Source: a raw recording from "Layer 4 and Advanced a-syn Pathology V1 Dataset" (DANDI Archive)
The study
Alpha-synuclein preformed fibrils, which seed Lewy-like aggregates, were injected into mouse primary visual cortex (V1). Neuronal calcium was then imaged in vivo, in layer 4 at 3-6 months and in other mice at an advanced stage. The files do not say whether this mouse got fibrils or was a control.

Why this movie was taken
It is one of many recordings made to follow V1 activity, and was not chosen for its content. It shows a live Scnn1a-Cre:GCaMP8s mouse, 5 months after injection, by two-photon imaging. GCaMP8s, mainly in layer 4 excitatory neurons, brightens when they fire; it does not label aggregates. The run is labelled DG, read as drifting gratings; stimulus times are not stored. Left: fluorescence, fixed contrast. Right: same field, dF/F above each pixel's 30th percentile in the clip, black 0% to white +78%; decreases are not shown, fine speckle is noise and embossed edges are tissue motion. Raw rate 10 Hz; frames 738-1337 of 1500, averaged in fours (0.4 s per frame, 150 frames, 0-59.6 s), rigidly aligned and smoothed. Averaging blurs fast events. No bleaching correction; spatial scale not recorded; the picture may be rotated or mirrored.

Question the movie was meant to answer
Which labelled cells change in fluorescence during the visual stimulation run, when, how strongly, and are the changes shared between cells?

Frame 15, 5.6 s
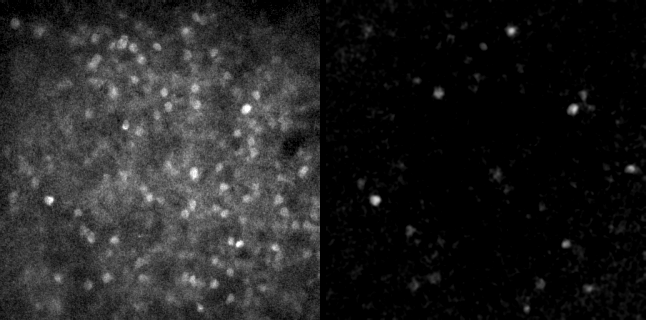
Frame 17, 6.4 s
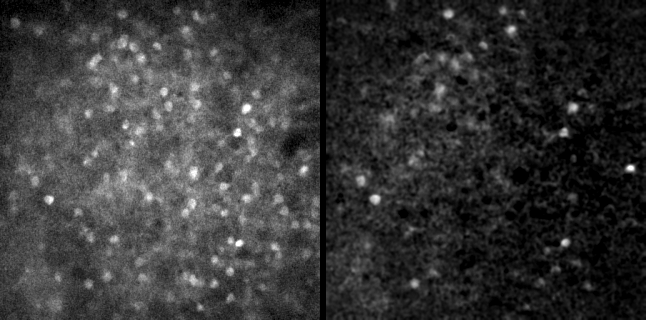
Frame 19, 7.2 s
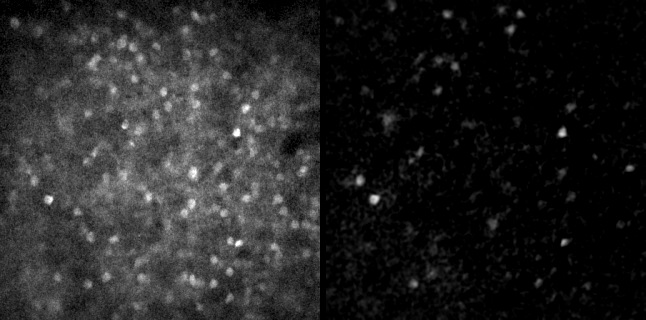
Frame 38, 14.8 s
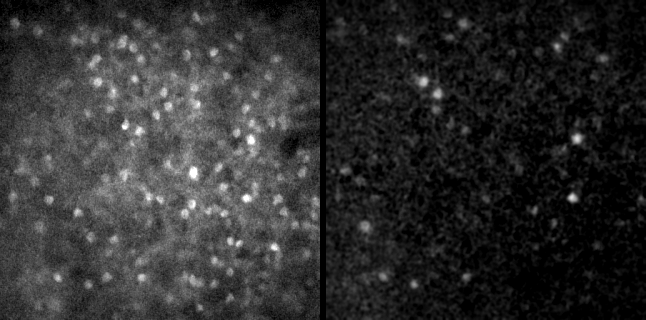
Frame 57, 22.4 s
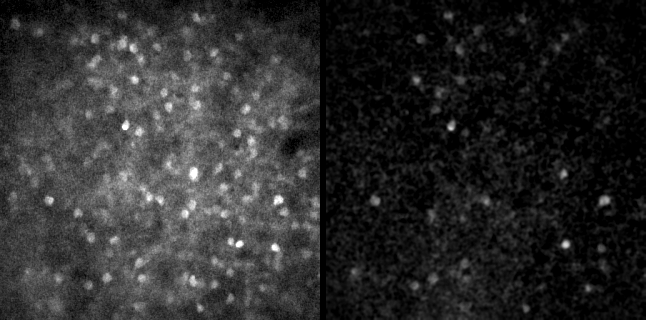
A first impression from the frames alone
A repeated handover makes a prediction testable in unshown raw frames. The lower neuron turned on near 4.8, 19.6, 31.6 and 44.0 s as each of the first four bouts of the first neuron ended. For bouts 2 to 4 this is about 4-5 s after onset (15.6, 26.4-27, 40.0 s). The onsets are unevenly spaced, so a fixed repeating cycle fits poorly, but a randomised grating list or an internal sequence remains possible. The fifth bout starts near 57.6 s, so the clip ends before its follower would be due. A consistent lag with irregular bout spacing would favour a linked sequence over two independent rhythms.

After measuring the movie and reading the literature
Tissue jolt marks switch between two neuron groups
Four times in a minute a set of 13 visual-cortex neurons dimmed and four others brightened, each time within about two seconds of a brief jolt of the tissue, so a shared event such as a body movement may explain the 'handover' better than one cell passing activity to another.

The first reader saw one neuron (A) hand over to a distant one (B) four times. The pixels bear this out: A's bouts end at 3.2, 18.8, 31.2 and 43.6 s; B reaches half height at 4.4, 19.6, 31.6 and 44.0 s, well above noise and not through bleed from its neighbour.

The cause cannot be tested here: no stimulus, running or pupil record exists. Nor is A-to-B linkage shown. Among 115 active cells a lagged correlation as strong is not rare (p 0.107). Counting complete handovers does exceed independent shifts, 13 pairs against 2.6, but in 0 of 5 other movies, and such a count shows shared timing only.

The shared timing leaves a mark on the image. Sharpness, measured from the least variable pixels, dips strongly four times, and 4 of 4 dips sit on the handovers. Around them 13 of 115 cells fall every time, against at most 3 for shifted times; four rise every time, which one shift exceeded. The population change is similar across events (mean r 0.59 against -0.01). So in this clip the handover is part of a change at a shared event.

Evidence against must stand beside this. The dip threshold was set after looking, and a weaker dip at 50.4 s has only a small B bump. Residual shifts near 34.8 and 49.6 s bring no B onset. Blur itself dims cells, so some falls may be optical. In a second run from this mouse, B's one large event follows the only blur event while A stays on, and three of four A falls have no B rise; but that event was shared with neighbours, B was not among the best blur followers, and only 5 of 143 cells followed blur. Blur events in four more movies were not examined for a switch.

Processing could matter. Four-frame averaging hides any order finer than 0.4 s among jolt, fall and rise; rigid alignment leaves warping; the excerpt is 60 of 150 s and holds four events. Measurements used the left panel, so the right panel's baseline is not involved. Sharpness recovers while B stays bright for about 3 s, so lost focus alone is unlikely.

I infer body movement, perhaps prompted by gratings: two runs from this mouse show a 4 s rhythm, this one does not. Why A rises 3-5 s before the jolt, in the three bouts where this is visible, is open. Layer 4 locomotion modulation is known (PMC5030095); only this clip's repeated switch is new. Treatment is unknown. The test is to align the full run with stimulus and running records.

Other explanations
1. Successive grating conditions driving each group (about 18%; may act with movement). For: 3-5 s bouts, group-wide changes; about 4.0 s clock in rec_16239396 and rec_16239393 (pointwise p 0.018, 0.002). Against: no 4 s clock in the main clip (p 0.53); a shuffled list would rarely put B after A four times of four; gratings alone would not blur the image, though they may startle. Not excludable without stimulus times.
2. Linked internal sequence, A to B (about 5%). For: 4 of 4, irregular spacing; pair excess. Against: shared jolts can explain it; cross-correlation unremarkable; in rec_16239396 B fires during A's bout and three of four A falls have no B rise. B's identity there rests on registration (patch correlation 0.67) and its position beside B2.
3. Focus or motion artefact (about 7%). For: blur at every switch; negative blur correlation in many cells. Against: sharpness back to 0.97-1.00 while B stays high about 3 s; A rises without blur; B2 flat at three of four. A small lasting axial shift cannot be excluded, especially at 4-8 s.
4. Chance pairing picked by eye. For: cross-correlation alone is not unusual; only four events. Against: event-based excess, 13-cell fall and repeatable change vector.

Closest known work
Nearest: PMC5030095 (opened, passages): two-photon imaging of mouse V1 including layer 4 excitatory cells; 47% of excitatory cells locomotion-responsive during visual stimulation, about 10% inhibited in darkness; layer 4 like layer 2/3. Same: behavioural modulation of mixed sign. Differs: running measured; passages read describe no repeated group switch at brain jolts. Left as new: only this single-clip switch, four events, with its cause untested.
PMC5289925 (opened, passages): V1 cells have stable locomotion correlations from -0.30 to 0.81. Differs: no handover in passages read.
PMC9905016 (opened, passages): apparent sensory responses in V1 predicted by small uninstructed movements. Differs: sounds, Neuropixels, video.
PMC8376248 (opened, passages): V1 ensembles and seqNMF sequences persisting across days; example cells with negative and positive locomotion correlation. Differs: layer 2/3, about 1 s windows.
PMC8643497 (opened, passages): fibril-seeded mice, somatosensory layer 2/3, hyperactivity and synchrony. Differs: area, layer, question.
PMC9534749 (abstract only): saccade activity in V1; a possible gaze contribution.

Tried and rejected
4 s grating clock in the main clip: not detected with a block-shuffle null; an earlier looser null flagged many periods because it destroys synchronous volleys, so it was not used. Lag cross-correlation as proof of linkage: p 0.107, no excess of pairs; the group-level version is no better (p 0.107 here; 0.147-0.153 in rec_16239396, where the two groups are coactive, zero-lag r 0.65). Same raw-time responses for A and B in the 15 s overlap of the two runs: no match (r -0.11, -0.15). A motion script failed on a software version, redone. Not run: group switch at blur events in the four remaining movies. Not possible: raw frames 1338-1500, so the prediction for after 57.6 s is untested.

